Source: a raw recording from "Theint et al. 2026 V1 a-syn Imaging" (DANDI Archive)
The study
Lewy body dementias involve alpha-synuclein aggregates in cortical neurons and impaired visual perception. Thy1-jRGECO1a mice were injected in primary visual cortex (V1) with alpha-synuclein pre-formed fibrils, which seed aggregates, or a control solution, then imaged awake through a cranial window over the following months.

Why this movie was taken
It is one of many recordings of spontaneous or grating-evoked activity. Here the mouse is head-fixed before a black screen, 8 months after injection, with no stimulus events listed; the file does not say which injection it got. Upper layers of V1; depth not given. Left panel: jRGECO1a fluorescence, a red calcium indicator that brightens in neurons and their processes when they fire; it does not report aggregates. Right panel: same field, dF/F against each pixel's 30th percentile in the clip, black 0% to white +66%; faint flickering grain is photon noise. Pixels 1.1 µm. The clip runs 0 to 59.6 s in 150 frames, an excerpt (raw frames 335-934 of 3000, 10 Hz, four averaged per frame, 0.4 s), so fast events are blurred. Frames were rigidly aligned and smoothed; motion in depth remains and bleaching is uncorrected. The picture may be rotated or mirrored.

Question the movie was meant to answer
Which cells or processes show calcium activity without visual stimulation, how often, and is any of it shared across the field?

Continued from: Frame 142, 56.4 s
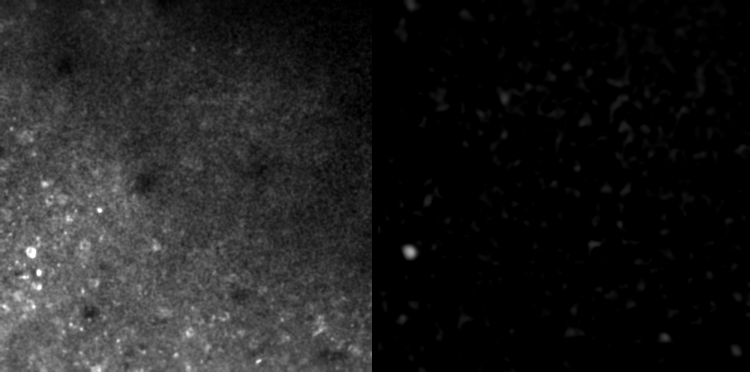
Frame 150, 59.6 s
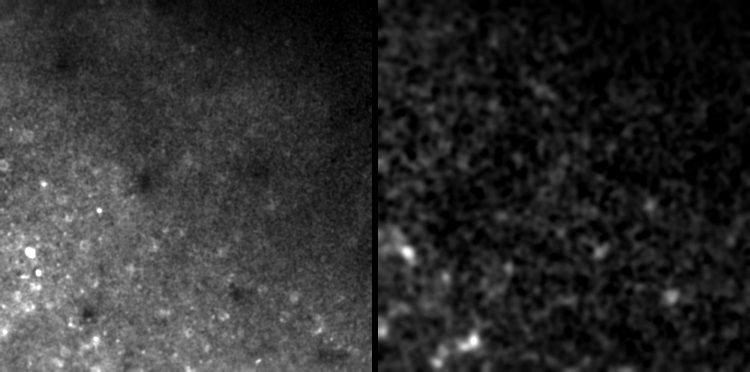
The network stays nearly silent while a few neurons fire, then swings back into shared activity. The lone dense-cluster soma stays raised at 56.8 s and is lost by 57.2 s, as a brief burst would be. Near the field's edge, a soma stays at about the ceiling at 56.8-57.2 s and then fades over the next second, while another about 60 µm away peaks at 57.2 s, falls and rises again at 58.0 s with neuropil almost absent, so it probably fires in two bursts.

By 58.4 s neuropil rises everywhere and several widely spaced somata appear; both have dropped at 58.8 s and return by 59.2 s, and one of the somata remains raised but weaker at 59.6 s. Shared input probably comes in two pulses, with at most a slight tissue shift. By 59.6 s the same dense-cluster soma is strong again, probably a second burst, and a source below the small vessel, first seen at 58.4 s, has recovered to become as strong.

The minute therefore shows sparse, repeated firing by changing sets of cells over a fluctuating shared signal that behaves mainly like neuropil calcium, since the resting structure seldom changes with it.

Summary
Pyramidal neurons in upper V1 signal by spikes that admit calcium, which jRGECO1a reports. Recurrent cortical, thalamic and arousal-linked inputs are known to drive such firing without visual stimuli; none was measured here. Over this minute the network stayed active but sparse. A ring-shaped soma was elevated at 0.0 s and near baseline by 0.4 s, and other cells then took turns. Shared rises, in which neuropil brightened widely and separated somata often joined, were largest at 23.6 s (about 15% in field-averaged fluorescence), with others at 1.2, 4.4, 7.6, 12.4, 16.8, 32.4, 34.8, 47.2, 49.6, 53.6 and 58.4-59.6 s. Lulls fell between them, deepest at 5.6, 33.6, 36.0 and 54.8 s. Membership changed between rises, and some cells outlasted them, as at 17.2-18.0 and 24.8-25.6 s. Single somata also fired against nearly silent neuropil at 56.4-58.0 s. In V1 of Thy1-jRGECO1a mice the signal halves in about 0.11-0.18 s (PMC6181368), so loss within one 0.4 s bin fits clearance, and signals lasting a second or more imply continued spiking. Resting structure stayed sharp through the deep lulls, so movement in depth is not their main cause; slight shifts are possible at 23.6-25.2, 32.0-32.8 and 58.4-59.6 s.

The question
The movie answers partly. Which elements: mostly compact or ring-shaped sources, probably somata (0.0, 16.8, 59.6 s), with diffuse neuropil; single processes were not securely resolved, though a punctum at 10.0 s may be one. How often: about 120 sites rose at least 25% above their surroundings, in some 220 episodes; about 60% did so once and about 25 three to eight times, such as a soma beside the small vessel. Shared rises of varied size came irregularly, typically every 2 s and from about 1 to 7 s apart. Averaging hides single spikes, and a slow 5% baseline decline, perhaps bleaching, makes late activity look weaker. Sharing: yes. More somata were active when the field was brighter (correlation about 0.6, against 0.13 expected by chance), with distant cells joining at 16.8, 23.6 and 47.6 s, yet each rise recruited different cells. Quiet puncta did not brighten in proportion with the field, so changing illumination does not explain the rises; common input is likely, its source unknown. Shared fluctuations of similar size occurred in another recording of this mouse and in two other mice. Any effect of fibrils is not addressed.

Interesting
1. One soma beside the small vessel fired in many episodes and often for over a second (8.4, 16.8-18.4, 20.8, 40.8, 46.8, 49.2-49.6 s), sometimes after a shared rise and sometimes before it, with no fixed delay. A neighbour almost 20 µm away fired at 24.4-25.6 s instead. It may be more excitable or have its own input. Confidence: high for repetition, low for the cause. Test: faster imaging over many events, with targeted recording of the cell.

2. Neuropil and somata dissociated: somata were active with little neuropil signal at 25.2-25.6, 33.6 and 56.4-58.0 s, and neuropil was raised with few strong somata at 7.6 and 28.4 s. Neuropil also dimmed regionally (30.8 s). This could reflect axonal input separate from local output; in mouse V1 neuropil is known to be far more coherent over space than single cells (PMC5519560). Confidence: moderate to high for the pattern, low for the cause. Test: axonal and somatic indicators in two colours, with pupil and running records.

3. Several compact puncta stayed bright in raw fluorescence from 0.0 to 59.6 s with little dF/F. They may be lysosomal indicator, known for jRGECO1a (PMC4846379), lipofuscin or swollen neurites. Confidence: high that they persist, low on identity. Test: spectral imaging, then LAMP1 and phospho-synuclein staining of the same tissue, compared with control-injected mice.

